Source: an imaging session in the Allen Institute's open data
# Many messages, few bursts: the inputs to a visual cortex neuron, and a neighbour that answers small patches

For more than an hour, the synapses on one neuron in a mouse's primary visual cortex reported what was on a screen. They signalled which way stripes moved, when they appeared and how long the screen had been blank. The neuron itself produced only 13 large calcium events and no clear visual response. Then, in the last five minutes, the gratings shrank to small patches, and a neighbouring cell whose dendrites crossed the first became vigorously active. Many of the imaged synapses shared that neighbour's preference for patches over gratings that filled the screen.

## The cell and the experiment

A pyramidal neuron in the upper cortical layers collects thousands of excitatory synapses. They come from layer 4, from neighbouring pyramidal cells, from other cortical areas and from the thalamus. Each releases glutamate when its own axon fires, so watching a synapse gives a view of a cell upstream. The neuron weighs these messages against inhibition and turns a small part of them into spikes.

This neuron, in a four-month-old male mouse, carried two sensors. A fast green one, iGluSnFR4f, reported glutamate arriving at its surface. Sensors of this generation can detect single vesicles (Nature Methods, 2025; PMC12904790). A red one, RCaMP3, reported calcium, an indirect sign of firing. It was faint in this neuron and bright in some fibres from other cells. The Allen Institute's SLAP2 two-photon microscope followed the cell body and nearby dendrites about 115 µm deep, and more dendrites 30 µm higher. Depth and shape suggest a layer 2/3 pyramidal cell.

There were 91 distinct release sites, 33 in the lower plane and 58 in the upper. They are called synapses here, though some may combine close neighbours, and they are a small, active sample of the whole. Fourteen of the lower sites overlap another cell's dendrites and could belong to it.

The mouse had no task and was free to run on a disc. The same neuron had been imaged in an earlier session. Over 73 minutes the mouse saw full-screen gratings drifting in 14 directions, and a 27-minute stretch of one grating repeated every 0.7 seconds that occasionally came early, came late or was left out. The same grating later appeared at random intervals. After some moving patterns and synthetic films, the session ended with 20° patches of grating shown at 81 positions.

Responses below are percentage changes in sensor fluorescence, with standard errors. All measurements come from this one session in one mouse.

## The neuron rarely bursts, while a neighbour answers patches

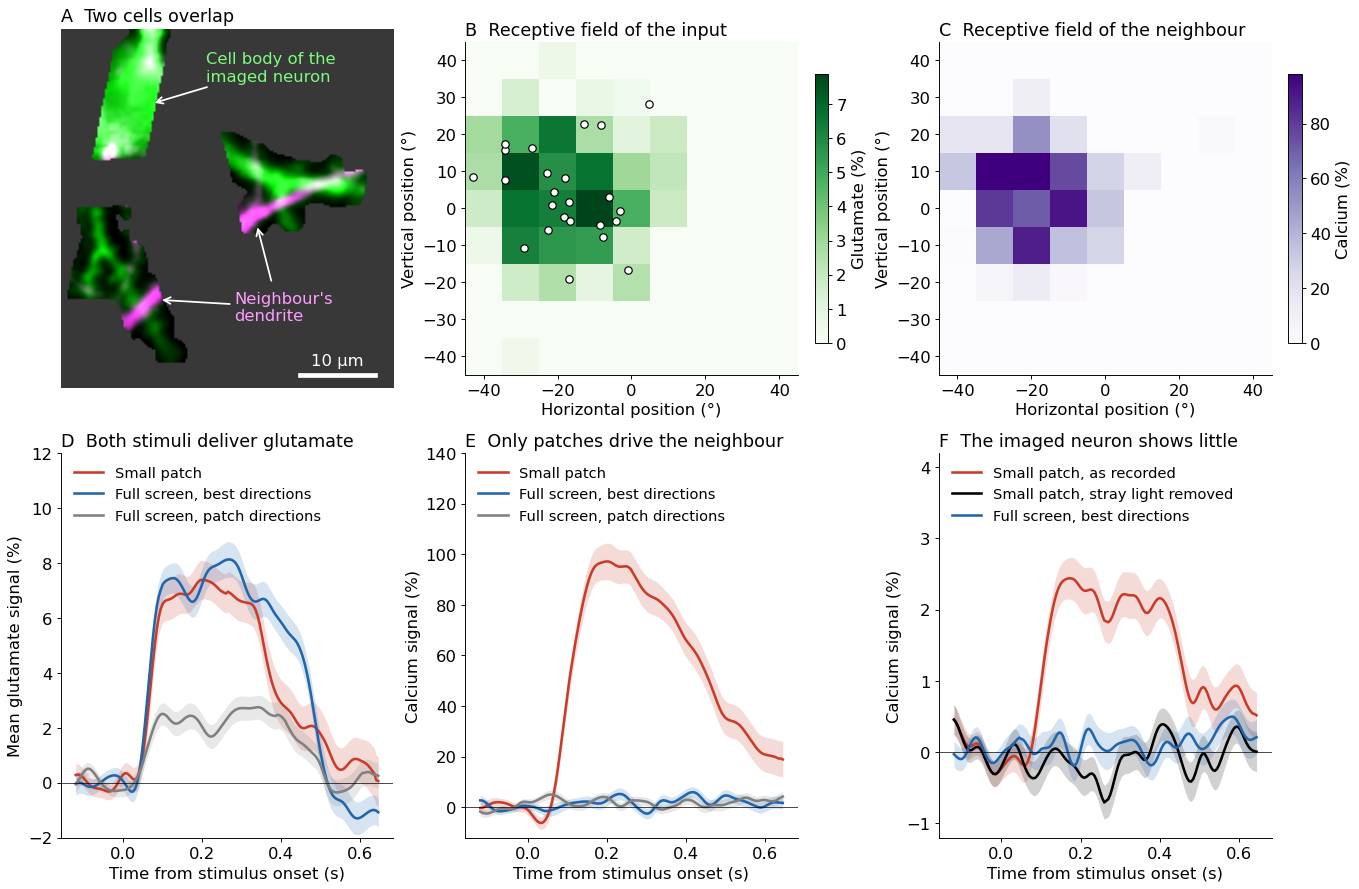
*A: the glutamate sensor (green) and calcium sensor (magenta); grey areas were not scanned. B, C: mean responses at each patch position. White dots mark the receptive field centres of single synapses. D to F: responses to patches near the field's centre and to full-screen gratings. Note the different scales in E and F.*

The neuron's large calcium events, which appeared together in the cell body and the upper dendrites, were rare. There were 13 in 67 usable minutes, where chance coincidence would give one. They raised the signal at the cell body by 8 to 23% and probably mark bursts of spikes. All came while the mouse sat still, as it did for two-thirds of the time, and none came during the patches.

A second calcium signal came from red fibres that cut across the neuron's dendrites. These stayed quiet during the neuron's own events. They rose and fell together from trial to trial, with correlations near 0.7 even 90 µm apart, so they are most likely the dendrites of one neighbouring cell.

This neighbour was highly selective. Well-placed patches raised its calcium by 86 ± 6%. Full-screen gratings moving in the same directions raised it by 2 ± 1%, and none of the other directions did much better. It produced about 29 large events per minute during the patches, against 0.4 in the rest of the session.

Its receptive field, the part of visual space that drives it, was 34° wide at half height. The field of the summed glutamate input to the imaged neuron was 41° wide, and the two centres lay within about 2° of each other. Such agreement is expected, since neighbouring cells in visual cortex look at nearly the same place.

The imaged neuron had no clear response to either stimulus. Central patches raised glutamate, averaged over all synapses, by 7.1 ± 0.6%, and full-screen gratings in the two most effective directions raised it by 7.2 ± 0.5%. Its calcium changed by only 0.2 ± 0.2% for the full screen. A rise of 2.2% for patches matched the 2.3% expected from the neighbour's stray light, judged from the neighbour's events earlier in the session. With that light removed, −0.2 ± 0.2% remained. The faint sensor could have missed single spikes, so the neuron need not have been silent.

The likely mechanism of the neighbour's selectivity is surround suppression. Other work shows that somatostatin interneurons in mouse visual cortex pool excitation over a wide area and inhibit layer 2/3 pyramidal cells when stimuli grow large (Adesnik and colleagues, 2012, reviewed in PMC3650670). Inhibition was not measured here. Stillness is not the explanation, because full-screen gratings were just as ineffective when the mouse sat still. However, the patches came only at the end, had stripes half as wide, flickered twice as fast and had slightly lower contrast, so size may not be the only cause. Nor did everything nearby ignore the full screen: a few other red fibres, perhaps from a third cell, responded to it.

## Patches and full screens arrive through different synapses

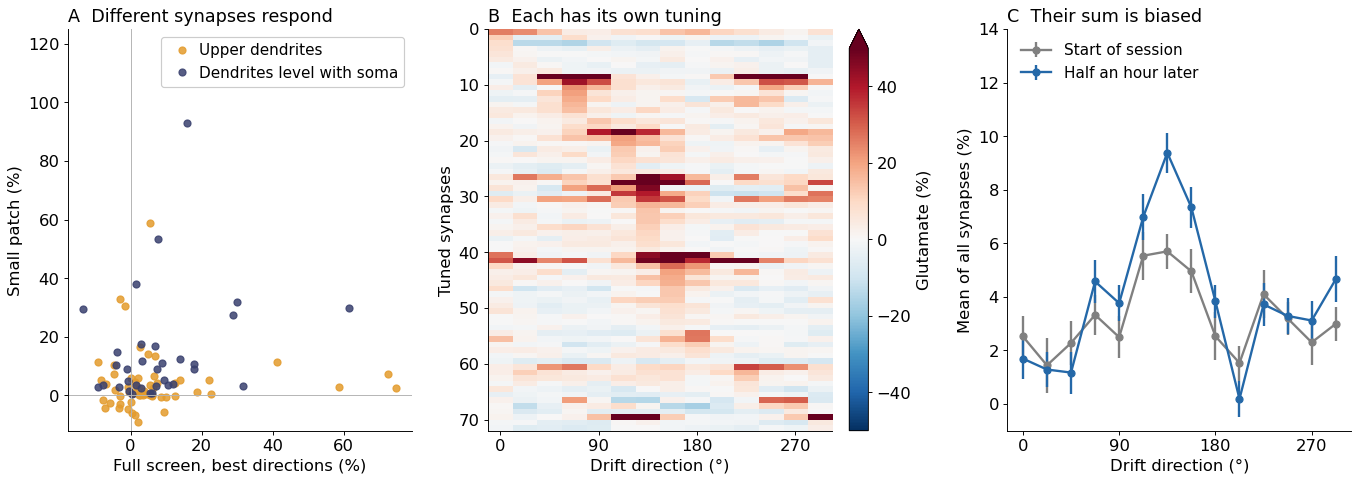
*A: each synapse's response to central patches and to the best full-screen directions. B: direction tuning of the 72 tuned synapses, sorted by preference. C: mean input before and after the long run of repeated gratings.*

The two similar glutamate totals were made of different parts. Across synapses, the response to a patch said almost nothing about the response to the best full-screen gratings (correlation 0.13). Noise is not the reason, because each pattern repeated well between halves of its own trials (0.92 and 0.97). Twenty-four synapses responded by more than 10% to patches and 20 did so to the full screen, but only seven did both. The two stimuli moved in different directions, but even with directions matched the correlation was only 0.27.

Twenty-four synapses had clear receptive fields that held up on separate trials. These were typically 23° wide, little more than the patch itself. Their centres lay a median of 14° from the common centre, so the broad field of the summed input is built from smaller, offset ones. Synapses within 10 µm of each other had fields no closer together than those of distant synapses.

These inputs, singled out by their patch responses, mostly responded little to the full screen. Their median response was 39% to their own best patch and 3.5% to full-screen gratings moving in the same directions. Fourteen responded over twice as strongly to the patch as to the best of all 14 full-screen directions. The most extreme gave 132% to a patch and at most 4% to the full screen. For matched directions, the total input was three times smaller for the full screen than for a patch. A preference for patches therefore already exists upstream, and cells here could inherit part of it.

Patches drove the synapses level with the cell body more than the upper ones, 12% against 3%, whereas the full screen drove both about equally, 8% and 7%. Much of this difference came from the 14 sites that overlap the neighbour. Without them, the lower synapses gave 7% to patches, and the overall totals were 4.2% for patches and 6.9% for the best full-screen gratings. The neuron itself may therefore receive somewhat less glutamate from patches than from the best full-screen gratings.

## A few synapses give the input a favoured direction

Seventy-two of the 91 synapses distinguished among drift directions better than shuffled trials allowed. The summed response reached half its height about 65 ms after the grating appeared. Together, the synapses identified which of 14 directions had been shown on 50 to 59% of single trials, where chance is 7%, even when their tuning was taken from half an hour earlier or later.

Their preferences were lopsided. Half of the tuned synapses peaked in just three neighbouring directions, from 112.5° to 157.5°. The proportion was similar, 18 of 38, when counting only synapses at least 5 µm apart. These directions raised the mean signal by 6.6%, against 2.5% for roughly perpendicular ones. The bias was present from the start and was stronger half an hour later, both at rest and in running. The opposites of the two best directions were never shown, so it may be largely a preference for the stripes' orientation.

A small minority carried most of this drive. Ten synapses, picked on half the trials, supplied 60% of the net response to the favoured directions on the other half. Direction explained only 3% of the trial-to-trial variance at the median synapse, but more than 20% at twelve of them.

Cortical neurons are known to connect preferentially with similarly tuned partners, which could produce such a bias. It is tempting to read it as the neuron's own preferred direction, but its calcium signal was too weak to confirm this.

## A repeated grating turns some inputs on and others off

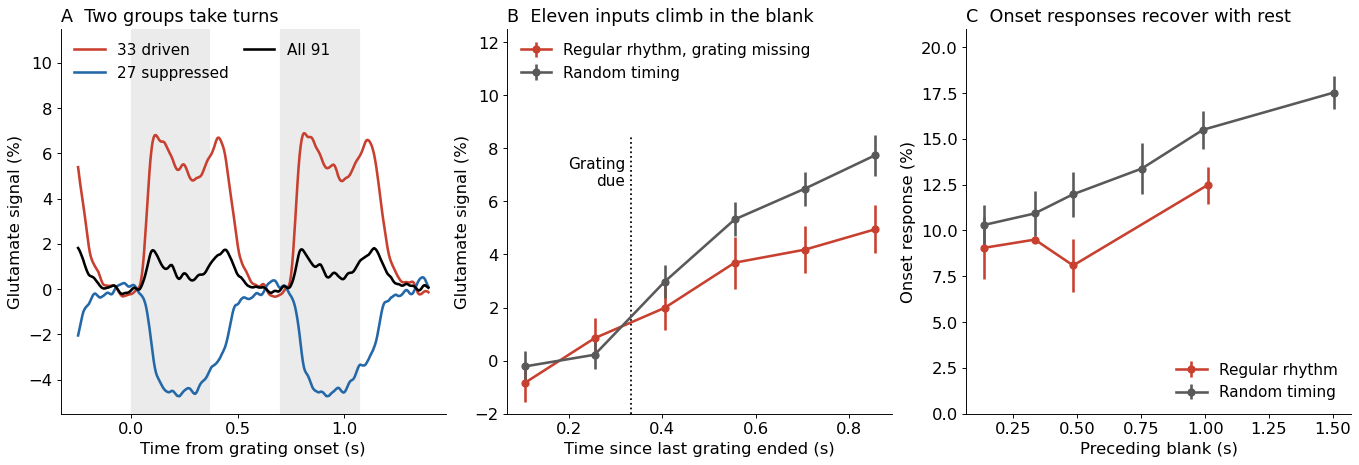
*A: mean responses to the repeated grating, shown in grey. B: slowly rising inputs during long blanks; they were chosen on the random-timing trials, which inflates that curve. C: signal of 19 onset-driven synapses just after grating onset, measured from a fixed baseline, so it includes any rise during the blank.*

The grating that was repeated over 2,100 times moved in one of the less effective directions. It raised the mean glutamate signal by only 0.9%, and this small number hid two opposing groups. Thirty-three synapses increased their signal by an average of 5.4%. Another 27 decreased theirs by 3.8% and recovered in each blank. The decreases cancelled nearly 60% of the increases.

The split was highly repeatable between odd and even trials (correlation 0.97) and persisted when the mouse was still. The tissue moved by less than 0.1 µm in step with the grating. The balance did depend on the stimulus: averaged over all directions, 46 synapses were driven and only ten suppressed.

The neuron thus receives excitation that signals the grating's absence as well as its presence. The suppressed inputs probably come from cells that are active on a grey screen and inhibited by large gratings, and some may come from cells that respond when a grating ends. Part of what looks like inhibition in a cortical neuron can be a withdrawal of excitation.

The driven inputs did not fade with repetition. The 19 synapses with the clearest onset responses gave 8.8% in the first quarter of the long run and 10.3% in the last. Any lasting habituation was either absent or already complete.

## Inputs track the length of a blank but show no clear surprise

The protocol asks whether cortex predicts when the next stimulus is due. These synapses gave little sign of it. When a grating was left out, the driven group stayed low and the suppressed group stayed high. Total glutamate differed from that of an ordinary grating by 0.1 ± 0.6%. No synapse produced a distinct pulse at the moment the missing grating was due. None changed its overall response significantly when a grating came early or late.

The inputs did carry elapsed time. Eleven synapses, identified during random timing, released progressively more glutamate as a blank went on. They did the same on separate trials with a regular rhythm, rising by 3.8 ± 0.7% between about 0.25 and 0.75 seconds into the blank. They climbed straight through the time at which the grating was expected.

The signal at grating onset was also higher after a rest. Under random timing it rose from 11% after a third of a second of blank to 16% after about one second and 18% after longer waits. In the regular rhythm, where a one-second blank was rare, it rose from 9.5% to 12.5%. About three points of each rise had built up before the grating appeared, so the response itself grew only modestly under random timing and not measurably in the regular rhythm. A surprising delay thus added no more than an unsurprising one.

Recovery from adaptation and from inhibition would explain both effects without any prediction. Recordings of cell bodies have found similar uninterrupted ramps through omitted images (Science Advances, 2025; PMC12094227), and nearly identical responses under predictable and irregular timing (Science Advances, 2026; PMC13496207). This session shows such signals arriving at single synapses. Only about 30 trials of each violation were usable, so small surprise signals could have been missed. Two synapses did differ between regular and random blanks, in opposite directions, but those conditions were recorded many minutes apart.

## Synapses mostly act alone, with one striking pair

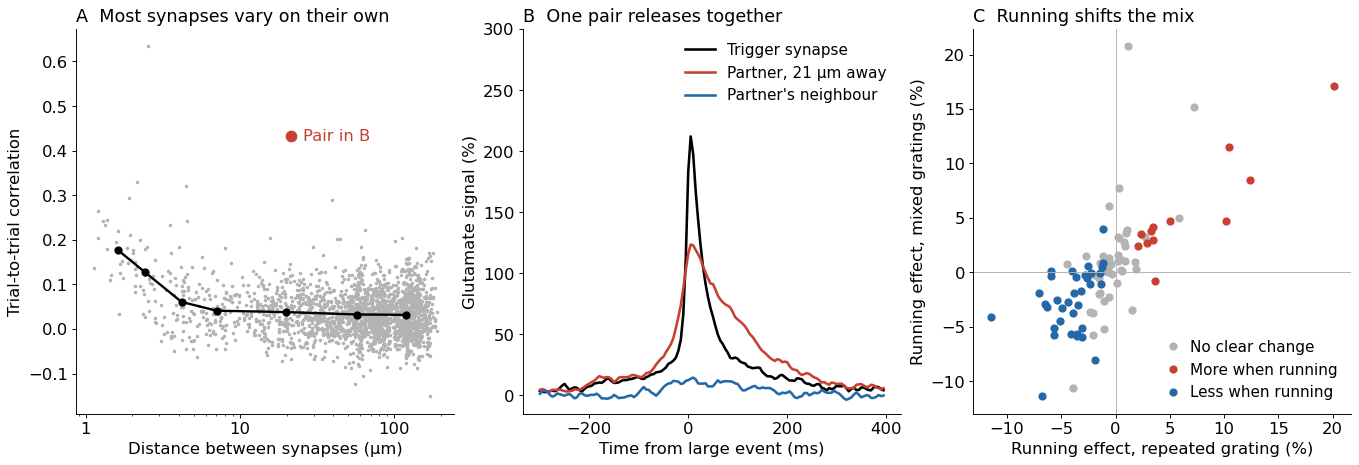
*A: shared fluctuation between synapses during the repeated grating. B: average signals around large events at one member of the coupled pair. C: the effect of running on each synapse in two separate sets of trials.*

Large glutamate events were brief and sparse. They lasted about 30 ms at half height and occurred about once every four seconds at the median synapse. Eight in ten synapses had rates between 0.11 and 0.41 per second. These are lower bounds on release, since smaller events are lost in noise. Events tended to cluster: 12% of the intervals were shorter than a quarter of a second, against 4% expected from random timing.

Synapses more than 10 µm apart shared little of their trial-to-trial fluctuation, with a mean correlation of 0.03. The strongest common pattern involved nearly all synapses but held only 5% of the variance, against 1.6% by chance. Measurement noise lowers both figures. Synapses within 3 µm were more alike, at 0.15, but overlapping light or spreading glutamate could explain that as well as clustered wiring could. A faint shared rhythm near 11 Hz followed tissue movement and was probably the heartbeat.

One pair stood out among 3,917 well-separated pairs. Two synapses 21 µm apart produced large events within 20 ms of each other 137 times, where six would be expected. The next strongest pair reached only six times its chance level, against 22 times for this one. The coupling lasted all session, at rest and in running, and it largely bypassed a synapse less than 2 µm from one partner.

The simplest explanation is one axon contacting the neuron twice. Electron microscopy finds more than one synapse in about 11% of connections between layer 2/3 pyramidal cells (eLife, 2022; PMC9704804). Only 24% of large events at one site had a match at the other, and 15% in the reverse direction, as unreliable release and missed events would predict. However, the two sites' direction tuning was only weakly similar, so two tightly coupled source cells remain possible.

Few synapses were wholly indifferent to the screen: fewer than one in ten failed every visual test. With so many repeats even a tiny modulation counts, including glutamate from an adjacent synapse. The typical synapse was measurably visual, yet most of its fluctuation was unexplained by the grating shown.

## Running changes the mix of inputs

The mouse ran for 28% of the session. Running is well known to amplify responses in mouse visual cortex, but it did not uniformly amplify the input to this cell. During the repeated grating, 12 synapses signalled more glutamate in running and 35 signalled less, though the exact counts depend on how slow drift is allowed for. Each synapse tended to behave the same way during the mixed gratings (correlation 0.72). One went from 0.28 to 0.93 large events per second, while another fell from 0.38 to 0.08.

Among the 17 most strongly driven synapses, running enlarged the visual response in about half and reduced it in the rest, with no reliable overall gain. The neuron probably samples upstream cells that respond to arousal in opposite ways. The small decreases deserve caution, because the dendrites dimmed by about 2% in running.

## What this neuron suggests

Position, direction, elapsed time and running were all represented on this neuron's dendrites, by synapses that largely fluctuated on their own and often changed in opposite directions. None of the gratings reliably turned that input into a large calcium event. A neighbour looking at the same part of the screen responded strongly, but only to small patches, a preference that many of the imaged synapses already had. How much of such selectivity is inherited and how much is added by local inhibition remains open. Interleaving gratings that differ only in size, while recording glutamate and voltage in the same cell, would help to separate the two.

